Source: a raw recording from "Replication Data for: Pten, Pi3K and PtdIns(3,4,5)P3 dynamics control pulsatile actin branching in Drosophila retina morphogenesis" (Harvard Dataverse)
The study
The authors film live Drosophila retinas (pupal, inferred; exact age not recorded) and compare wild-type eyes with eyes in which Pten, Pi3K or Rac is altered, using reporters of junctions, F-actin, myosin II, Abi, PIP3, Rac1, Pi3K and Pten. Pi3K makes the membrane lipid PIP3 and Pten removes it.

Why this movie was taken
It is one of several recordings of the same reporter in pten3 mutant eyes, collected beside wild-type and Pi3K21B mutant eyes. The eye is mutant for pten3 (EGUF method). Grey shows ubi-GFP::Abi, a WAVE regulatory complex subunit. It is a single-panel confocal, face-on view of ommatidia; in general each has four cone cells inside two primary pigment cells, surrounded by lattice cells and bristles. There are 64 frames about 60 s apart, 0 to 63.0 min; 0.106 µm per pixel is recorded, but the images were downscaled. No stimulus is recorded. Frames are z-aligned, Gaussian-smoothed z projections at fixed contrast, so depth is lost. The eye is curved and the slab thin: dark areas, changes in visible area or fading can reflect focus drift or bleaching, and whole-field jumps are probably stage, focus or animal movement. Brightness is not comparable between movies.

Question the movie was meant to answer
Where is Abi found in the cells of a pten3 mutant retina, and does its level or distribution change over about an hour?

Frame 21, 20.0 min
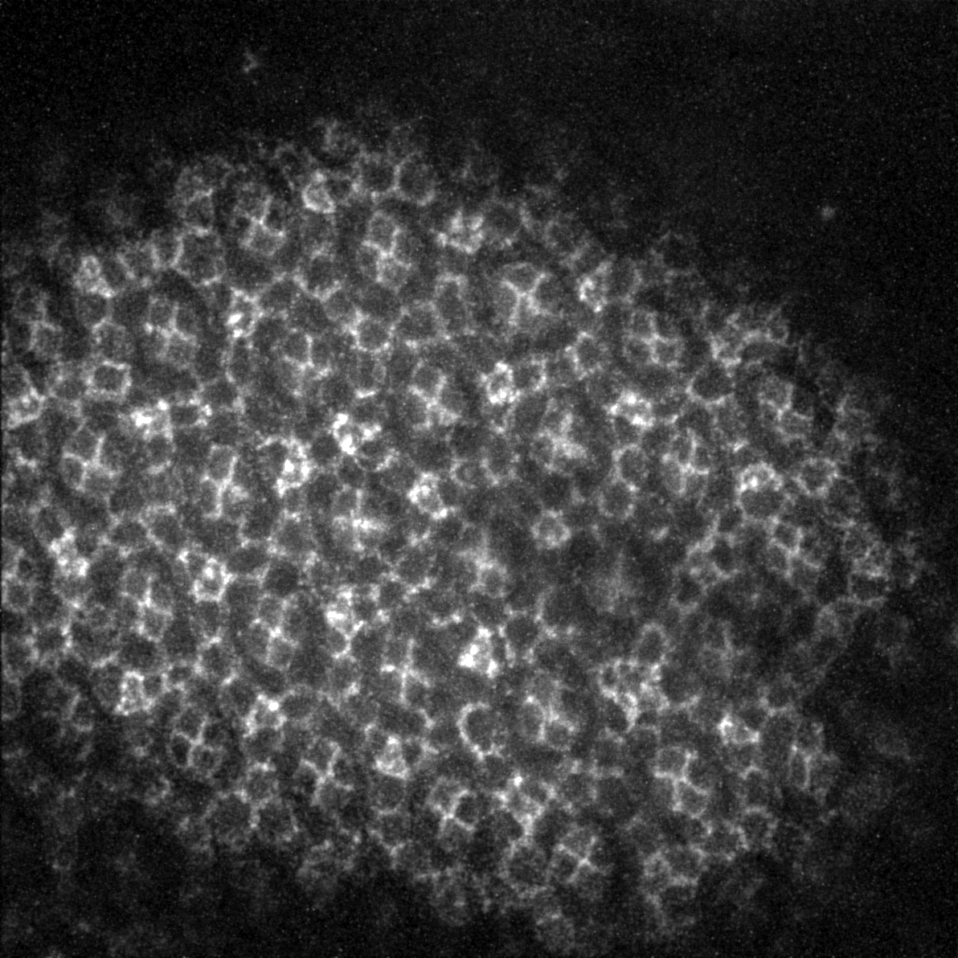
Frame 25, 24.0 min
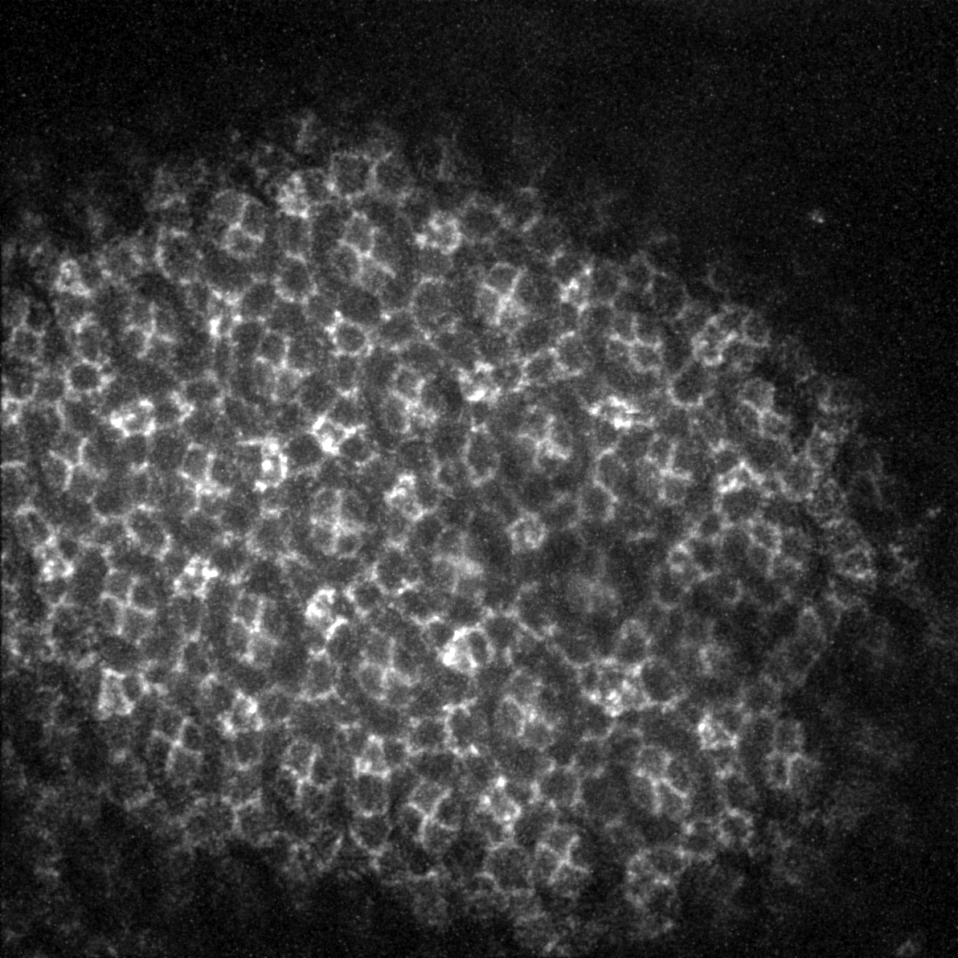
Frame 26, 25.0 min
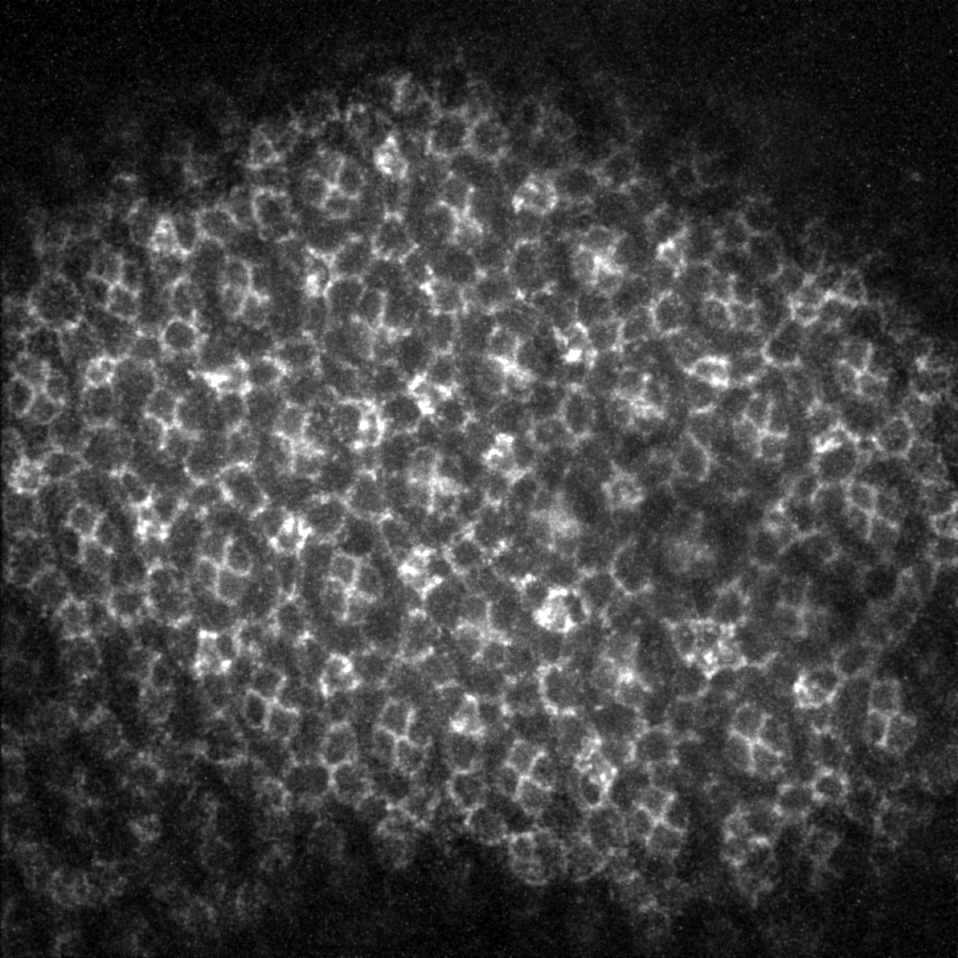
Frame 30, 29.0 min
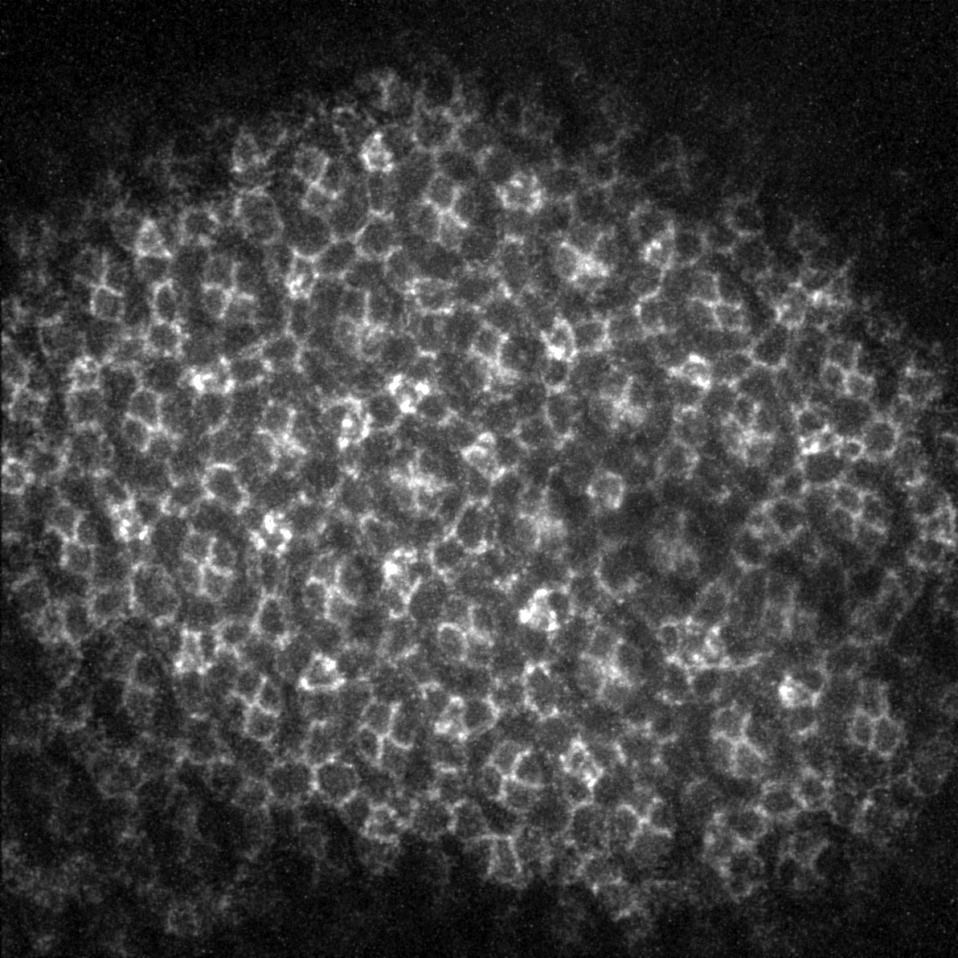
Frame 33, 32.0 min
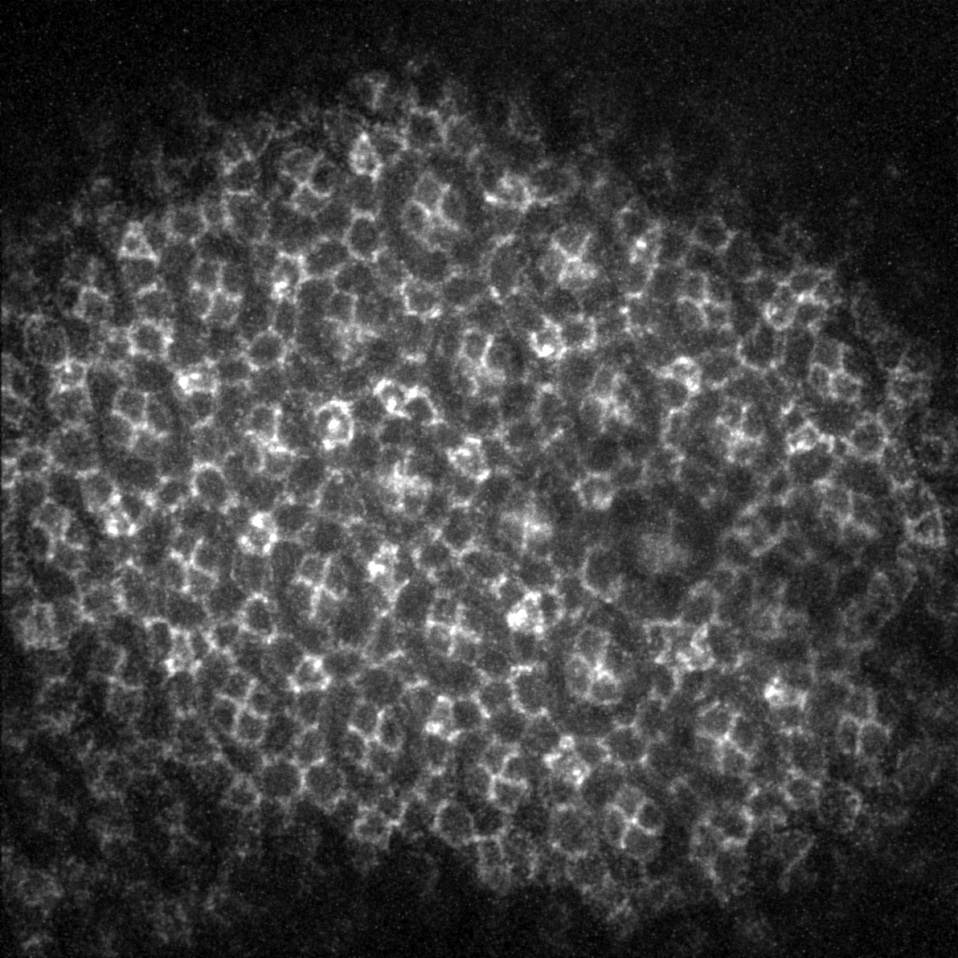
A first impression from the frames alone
Abi gathers at one lattice contact over about 8 min and then leaves, while neighbouring borders do not follow. Frames/notes: Abi on this contact climbed from 17 to 25 min (about 40% over its surroundings by the earlier measurement) and lost most of the excess by 31-36 min. Established: lattice contacts in this epithelium lengthen and shorten in pulses as protrusive actin and myosin II alternate, and PIP3 with Rac can promote WAVE activity. Inference: this is one slow WAVE recruitment cycle. If Pten limits how long PIP3 lasts, its loss might prolong such a cycle rather than change where Abi sits. The 25 min jump falls at the peak, so the rise is better supported than the decay.

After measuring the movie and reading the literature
Brief Abi brightening at one fly-eye cell contact
In one Pten-mutant fly eye, an actin-controlling protein brightened at one small contact between support cells for about six to eight minutes and then faded, but swings this large are expected by chance among hundreds of contacts and are commoner in wild-type eyes, so this contact says nothing about losing Pten.

The support cells of the pupal fly eye continually remodel their contacts. The reader saw Abi, part of the WAVE complex that starts branched actin, gather at one contact in a pten3 eye and leave.

The decisive test went against a special event. Scored at any time, 3 of 411 border points in this movie reach the target's excursion, and randomised traces that keep each border's slow variation give 5.45 on average. Dips are as frequent as rises (27 vs 23). No movie, 0 of 6, exceeded the randomised maximum at >=0.3. My earlier "none of 440 exceed it" used windows fitted to the event and is not a test.

What is seen still stands as a description. At a short contact above a ring-shaped bristle group, matched to the reader's words by inference, Abi rose 43% and then lost most of the excess, staying above half-height for about six minutes. The stage jump at frame 26 did not make it: frames 23-25 alone are up 38% and the median border changed -1.2% across the jump. Five of six nearby borders did not follow; the adjoining arm did. Signal summed over growing discs shows a local gain. The site brightened again near frames 53-55.

Cause is untested. The site is nearly a vertex, length could not be measured, and a contact tilting in the slab, or membranes converging, could produce this in a z projection. Cytoplasm beside it hardly changed, which argues against refocusing but not tilt. No actin, PIP3 or junction reporter is present.

The Pten reading gains nothing. Excursions >=0.2 occur at 77 of 1460 points in three pten3 eyes, 89 of 578 in two wild-type eyes and 11 of 300 in one Pi3K21B eye. Median widths are 4-5 min in pten3 and 6 in wild type, but this movie's long tail equals wild type, and the Pi3K21B eye has the longest, 8 min, opposite to the simple model. The genotype difference is a lead only: few eyes, uncontrolled age and image quality.

The source paper could not be read; its title concerns pulsatile actin branching under Pten and Pi3K. The nearest paper opened, PMC12848579, reports from earlier work that lattice contacts oscillate between contraction and growth. What remains new is one unexceptional example of Abi brightening, so I score it low.

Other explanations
1. Geometry: the contact tilts in the slab, or several membranes converge at a near-vertex: about 40% as the main cause (overlaps the explanation above). For: shapes change, site is nearly a vertex, projection only. Against, weakly: integrated signal rises locally; cytoplasm beside it hardly changes at the peak (raw 75 to 66, 65 to 67, 61 to 66, 74 to 75), which argues against a focus change but not against tilt.

2. Stage jump, refocus or registration: about 3%. Against: +38% before frame 26, median border -1.2%.

3. Pure camera noise: about 3%. Smooth over many frames. Selection of one extreme among 411 drifting borders is, by contrast, sufficient.

4. Pten loss prolongs a WAVE cycle: below 5%. Pulses in 3 pten3 movies have median widths 4.5, 4, 5 min against 6, 6 in 2 wild-type movies. Mixed evidence: in this movie the upper tail is as long as wild type (28% last >=8 min vs 24% and 27%; 90th percentile 11 vs 9.1 and 13), and the Pi3K21B eye has the longest (median 8 min, 55% >=8 min), opposite to a simple PIP3-duration model.

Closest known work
Nearest opened: PMC12848579 (passages). Its introduction says that in the pupal eye junctional actomyosin at lattice:lattice contacts oscillates between contraction and growth (citing Del Signore 2018, Malin 2022, 2024, Rosa-Birriel 2024). Same tissue and contacts; concerns actomyosin, not Abi. Left as new: only one Abi example in a pten3 eye, itself not beyond chance.

PMC9209458 (passages): summarises Del Signore 2018 as pulsatile extension by branched actin against contractile shortening at eye contacts; its own data are Abi-dependent protrusions in Pak3-depleted epithelium, a different tissue and gene.

Tried, not available: PMC5856465 (Del Signore 2018) and PMC8908789 (Malin 2022); likely closer precedents, by title only.

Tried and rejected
First registration script failed on an unsupported argument. Contact tracking by watershed gave 633 tracks; top-scoring ones were shortened or swapped segments with intensity opposed to length partly by construction, so its length correlations were not used. It found 10 rises and 5 dips >0.15 at frame 26, and 4-17 rises at other centre frames, so frame 26 is not special. Other candidate sites, e.g. (531,308), (709,566), (408,368), (654,333), were viewed and fitted less well. The time-shuffled null was too lenient because it removes slow drift; the phase-randomised null replaced it and lowered my verdict. Pten3 movie 3 and Pi3K21B movie 2 were not opened (limit of 5).

